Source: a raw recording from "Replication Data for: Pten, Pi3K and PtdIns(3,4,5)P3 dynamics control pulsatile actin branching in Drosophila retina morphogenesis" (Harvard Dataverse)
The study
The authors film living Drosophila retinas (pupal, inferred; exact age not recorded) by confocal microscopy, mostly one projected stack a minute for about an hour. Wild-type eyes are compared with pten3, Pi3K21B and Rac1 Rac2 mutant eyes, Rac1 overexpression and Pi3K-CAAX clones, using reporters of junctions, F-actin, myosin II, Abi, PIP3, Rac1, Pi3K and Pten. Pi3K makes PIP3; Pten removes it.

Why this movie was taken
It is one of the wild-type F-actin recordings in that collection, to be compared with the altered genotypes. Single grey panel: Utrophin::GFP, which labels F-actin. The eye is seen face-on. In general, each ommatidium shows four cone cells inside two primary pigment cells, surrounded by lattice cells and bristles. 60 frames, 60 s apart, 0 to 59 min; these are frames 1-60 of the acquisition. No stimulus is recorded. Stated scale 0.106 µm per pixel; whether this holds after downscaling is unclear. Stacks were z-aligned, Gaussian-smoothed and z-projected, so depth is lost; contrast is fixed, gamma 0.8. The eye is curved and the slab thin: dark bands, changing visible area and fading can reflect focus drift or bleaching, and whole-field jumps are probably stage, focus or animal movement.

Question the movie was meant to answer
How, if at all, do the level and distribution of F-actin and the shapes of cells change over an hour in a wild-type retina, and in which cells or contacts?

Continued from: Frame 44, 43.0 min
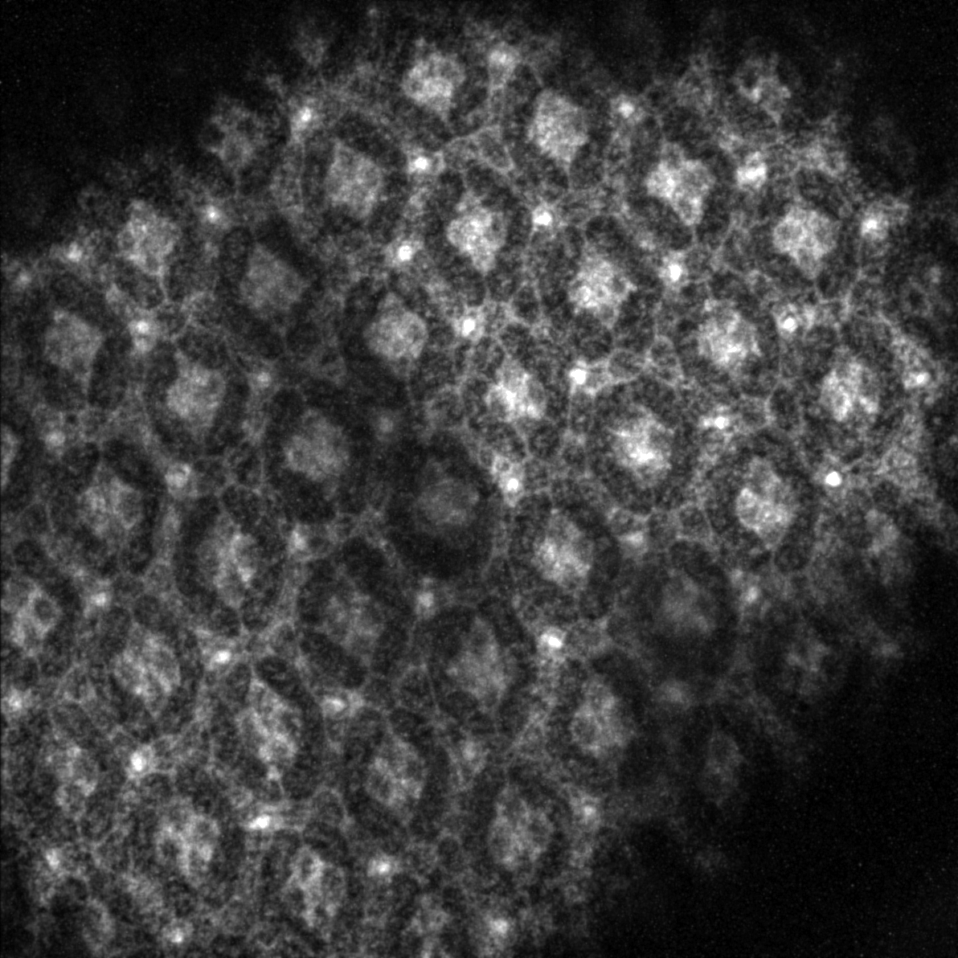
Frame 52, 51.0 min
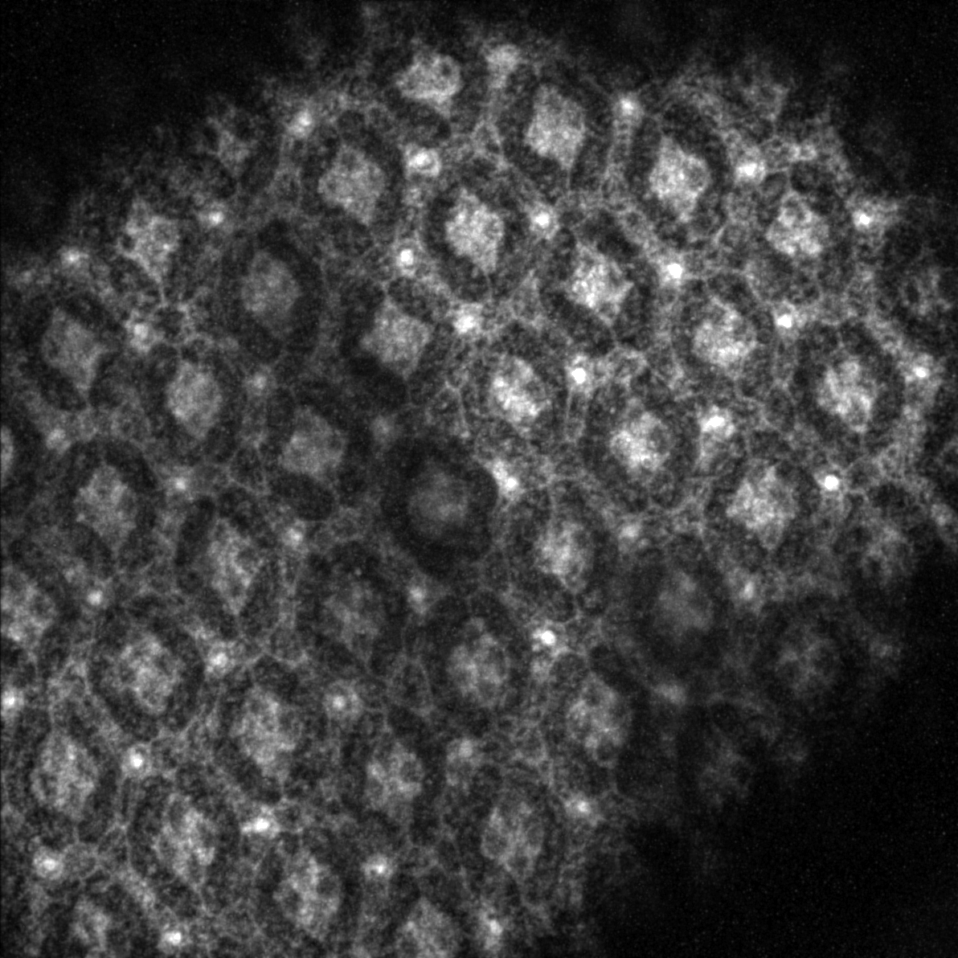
The cone cells keep remodelling their actin-rich apices on independent schedules, while the retina shows no clear neighbour exchange. One cluster in the brighter region is irregularly lobed at 43 minutes, its actin-rich area shrinks by about a fifth by 45 to 46, and it forms a fuller, pointed diamond by 50 to 51. One flank grows dim while its outer edge stays traceable, so a single cone cell probably lost and regained apical actin. Its neighbour nearer the rim goes from blocky to round, with a small actin-poor opening at 51.

At the far rim, the cluster that had opened two gaps by 43 minutes is filled again. Its total signal barely changes, which favours redistribution within the web over a change of depth. At the opposite edge one ommatidium fades to little more than half in its cone cells, with its primary and lattice cells dimming too, so that side is sinking out of the slab rather than losing actin in one cell type.

Primary cells show no common change relative to their neighbours. Paired actin lines outline an elongated strip of lattice at 51 minutes, while a small polygonal outline elsewhere blurs; both could be local contact recruitment. Bristle foci persist.

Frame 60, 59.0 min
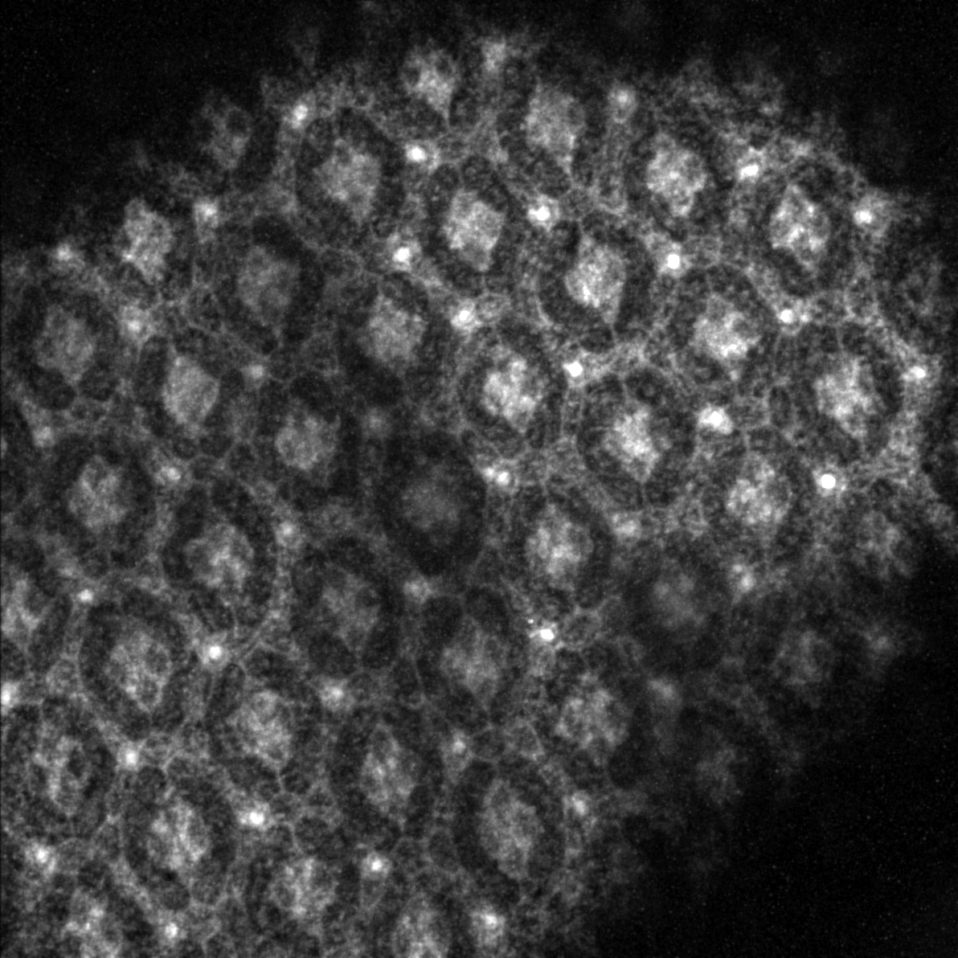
The cone cells keep reshaping their actin-rich apices independently to the end of the recording. In the brighter region, one central cluster is irregularly lobed at 51 minutes, diamond-shaped by 54, blunter around 55 to 56, and tapered again at 59. Its rimward neighbour opens and partly closes small gaps, then ends longer and more angular. Such reversals fit a web continually tensed and relaxed.

The paired lines along the lattice strip fade around 54 to 55 minutes and return by 58 to 59, so this contact actin comes and goes over a few minutes. At one edge, clusters with gaps dim by about a fifth, so the gaps there probably reflect sinking tissue.

Across the hour, this wild-type retina combines local, largely reversible actin remodelling with stable cell arrangement: cone cells stay actin-rich, primary cells actin-poor, and bristle foci persistent. In the interior, signal slowly falls by about 10% in cone and primary cells and 17% in the lattice, while one rim is nearly lost and the opposite rim brightens; bleaching and a tilting slab explain this more simply than actin loss. Without separate junction and myosin signals, protrusion and contraction cannot be distinguished.

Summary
This wild-type retina is an epithelium of repeating ommatidia in which F-actin is distributed by cell type. Throughout the hour, Utrophin::GFP over interior cone-cell apices is about 2.5 times that in primary cells and twice that in the lattice, with compact foci that probably mark bristle cells. Cell arrangement stays stable, with no clear neighbour exchange, while actin inside the cells is rearranged between successive minutes. Individual cone clusters change outline on their own schedules: one lengthens by 23 to 24 minutes and is nearly round again by 28; another loses and regains about a fifth of its actin-rich area between 43 and 49. Such changes typically last a few minutes, with no sign of a rhythm. Lattice contacts sharpen and blur without a shared trend. This fits local actin assembly and contraction within a stable tissue, but neither process is seen directly. The whole sheet shifts at 10 and 35 minutes, probably through animal or stage movement. Rim ommatidia brighten at the first shift, but interior borders sharpen at neither.

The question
Partly answered. The distribution among cell types is the clearest result, and the cone-to-primary ratio holds at 2.4 to 2.5 all hour. Interior signal falls slowly, by about 10% in cone and primary cells and 17% in the lattice, while one rim fades and the opposite rim brightens. In a second wild-type eye the same tissue brightened instead, so this is more likely bleaching and depth than a biological trend. Shape changes are best supported for the actin-rich areas of cone clusters, which vary by about 7% around a steady mean and reverse. In the lattice, some contacts and small cells gain and lose outlines, as at 7 to 18 minutes and along one strip from 51 to 59, but contact-length change is not established. The 10- and 35-minute jumps need alignment; rim brightness should not be compared across the first.

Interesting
First, a fine line joins the tips of the cone clusters to the lattice, at the expected primary–primary contact. It is present all hour and unaffected by either jump. Myosin II is denser there than between cone cells in other work [PMC5443664], so tension along it might hold the tips. Confidence is high that the line persists, low about tension. Laser-cutting it, with a junction marker, would test whether the tip recoils.

Second, neighbouring cone clusters reshape out of step: their area fluctuations show essentially no correlation here or in the second wild-type eye, so control is probably local to each ommatidium. Confidence is moderate for the asynchrony, because outline noise also lowers correlation, and low for its cause. Imaging myosin and Abi alongside a membrane marker would test this.

Third, averaging aligned frames shows that each cluster has a dense actin centre with dimmer lobes, one flank being consistently dimmest. The openings that come and go are therefore probably individual cone-cell apices, perhaps of unequal actin content. The small actin-poor compartments beside the primary rings keep their places all hour, so they are probably lattice-cell apices rather than vesicles. Confidence is moderate. A junction marker would identify each cell.

